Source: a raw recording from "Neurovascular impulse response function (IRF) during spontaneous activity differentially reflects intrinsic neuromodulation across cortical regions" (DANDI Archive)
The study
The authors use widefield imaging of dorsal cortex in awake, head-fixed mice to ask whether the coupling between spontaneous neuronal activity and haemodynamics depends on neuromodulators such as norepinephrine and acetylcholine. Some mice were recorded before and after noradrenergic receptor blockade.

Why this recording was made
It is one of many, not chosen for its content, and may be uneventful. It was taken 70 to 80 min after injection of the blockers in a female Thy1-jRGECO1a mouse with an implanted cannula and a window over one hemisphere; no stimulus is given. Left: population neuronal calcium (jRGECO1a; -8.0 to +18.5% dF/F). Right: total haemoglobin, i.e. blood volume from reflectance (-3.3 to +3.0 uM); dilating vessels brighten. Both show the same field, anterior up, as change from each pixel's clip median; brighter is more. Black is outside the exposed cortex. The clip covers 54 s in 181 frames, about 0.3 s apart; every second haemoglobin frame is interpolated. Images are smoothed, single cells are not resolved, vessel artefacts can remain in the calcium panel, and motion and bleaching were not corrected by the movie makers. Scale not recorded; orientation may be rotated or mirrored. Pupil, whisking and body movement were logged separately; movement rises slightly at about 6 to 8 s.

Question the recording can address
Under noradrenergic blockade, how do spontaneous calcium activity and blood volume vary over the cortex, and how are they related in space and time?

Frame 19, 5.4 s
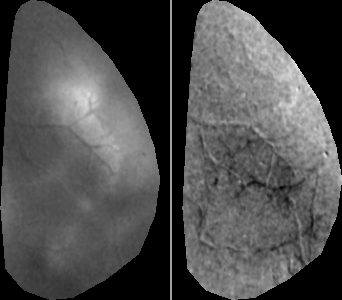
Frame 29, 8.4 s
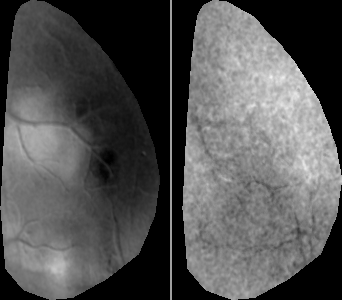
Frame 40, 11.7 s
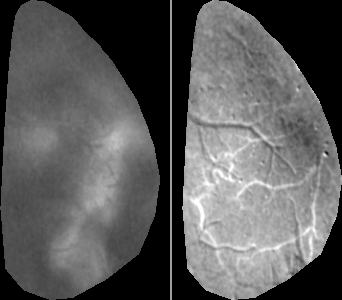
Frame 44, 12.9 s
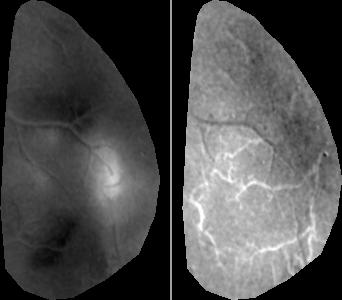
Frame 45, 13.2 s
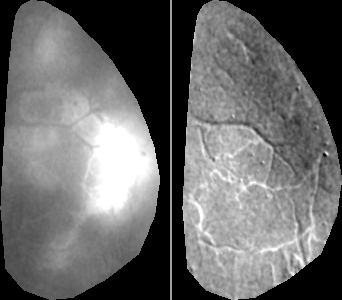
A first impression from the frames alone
Activity repeatedly restarts from the same small lateral focus. Seen: a compact calcium focus appears at nearly the same site at 4.5, 10.8, 12.9, 38.4 and 44.7 s. At 12.9 and 38.4 s it precedes a display-saturating burst within 0.3 s; at 44.7 s it is among the first sizeable activity after the shared silence, and it does not become a huge burst. The tissue just medial to it falls deepest silent (30.6, 36.9, 43.5 s). Established: slow-wave up states can start preferentially in excitable local networks. Inference: a fixed ignition zone sits beside a population that shuts down hardest, and the rest of the cortex decides whether ignition stays local or spreads. The notes describe the lateral core but not a fixed starting point inside it.

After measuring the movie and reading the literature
Lateral bursts start across a patch, not one spot
A small bright spot in lateral mouse cortex recurs in the frames first picked out, but only 2 of 24 activity upswings rise most there, so no fixed starting point is shown; a broader patch that simply fluctuates most explains nearly everything.

Slow bursts of cortical activity can begin at favoured, excitable places. The first reader proposed one such place here: a compact lateral point, beside the tissue that falls deepest silent, from which activity repeatedly restarts.

The test that matters went against it. Of 24 lateral upstrokes, two have their largest first increase within 16 px of the point, about what area predicts. The same test recovers bumps planted there. Onset counts at the point also lie within phase-randomised surrogates. The decisive experiments, onset mapping at 10 Hz and silencing the point, cannot be run on this movie.

What the reader saw is nevertheless partly there. All five named frames have a local calcium peak at x 109-116, but spread over y 160-190, along a vessel loop, and the deepest silent pixel is about 15 px medial in three of three silent frames. Two examples fail as starts. At 12.9 s the point is the remnant of activity already strong 0.3-0.6 s earlier, and at 10.8 s an anterior focus is more than twice as bright. After the 43.5 s silence a posterior site leads slightly at 44.4 s.

A broader lateral patch deserves more care. In the first rising frame it holds the brightest pixel in 11 of 16 larger bursts, in 17 of 25 in the other blockade clip of this mouse, and in 4 of 16 at baseline. The first count lies just above all surrogates, the second within those with indicator-like kinetics. Core rank scaled by each pixel's variability also exceeds all surrogates in both blockade clips. These results favour early recruitment. Against it, counts based on the rise itself are the same when time is reversed (10 and 10 of 16; 16 and 15 of 25), the scaled rise lies within surrogates, and the estimated lead of 26 ms is far below the 300 ms sampling. The patch is also the most variable lateral cortex, and first-rise rank follows variance (rho 0.86). I conclude that it is mainly where activity is largest; that it goes first is unproven.

Cause is untested. Blockade cannot be separated from the much greater movement and larger pupil in the single baseline clip, and these counts come from one mouse. Recurrent regional sources of slow waves in sensory cortex are known from anaesthetised mice (PMC5401891), and shifting burst starts from anaesthetised rats (PMC7835516). The source paper was not found; its abstract does not mention starting sites.

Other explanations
1. Broad core truly recruited first in bursts: about 12%. For: scaled-level ranks above surrogates, 11/16. Against: rise counts are time-symmetric; scaled rise within surrogates; 17/25 within the kinetic surrogate range; lateral correlation equal at +/-0.3 s (0.56); estimated lead 0.026 s, far below the 0.3 s sampling.
2. Fixed compact ignition zone beside the silent tissue: about 5%. For: five tight named peaks and three further raw onsets there. Against: 2/24 first-rise maxima; 0/55 scaled onsets within 12 px; one example is a tail.
3. Vessel correction artefact as the whole account: about 3%. It may fix where peaks appear, since they hug a vessel loop, but 10-18% events spread well beyond vessels.
4. Drug-specific early core (a sub-case of 1): cannot tell. Blockade and baseline differ, but there is one mouse and one baseline clip, with far more movement and a larger pupil.

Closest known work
Nearest: PMC5401891 (passages opened): voltage imaging in mice recovering from anaesthesia; global slow waves fall into a few motifs with sources in somatosensory and visual cortex. Same: recurrent regional origins in dorsal cortex. Differs: anaesthesia, voltage, global waves. Left as new: only the setting (awake, receptor blockade, local calcium bursts), and here an origin is not demonstrated.

PMC7835516 (passages opened): rat isoflurane bursts imaged at 40-120 Hz begin at small foci whose sites look non-ordered. Same: starts vary between bursts. Differs: species, anaesthetic, speed.

PMC10011502 (passages opened): ketamine/xylazine mouse calcium waves with recurring propagation modes. Differs: anaesthesia, whole-hemisphere waves.

PMC4712264 and PMC6342525: not opened, abstracts seen; slow oscillation review and local sleep waves in sensory cortex.

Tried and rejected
Onset maps with two thresholds and surrogates: no excess at the focus. First-rise maxima per upstroke: scattered, with planted controls. Rank tests and time reversal: raised focus rank, later narrowed by the rise-based and kinetic-surrogate tests. A first version of that last test returned no output and was rerun with fewer surrogates. Focus rise followed by burst: yes at 23.1 and 51.9 s, no at 14.7 and 27.3 s, not modelled. Window shift is excluded: 0 px for the other blockade clip, 3.4 px for baseline.

Could processing produce it? Clip-median subtraction cannot move a first-rise increment, but keeping every third 10 Hz frame can hide true origins and merge a start with its spread; smoothing widens and vessel correction can displace peaks; the 54 s excerpt and frame choice favour coincidences. Not runnable here: onset mapping at 10 Hz, atlas registration, movement-matched baseline, optical silencing.

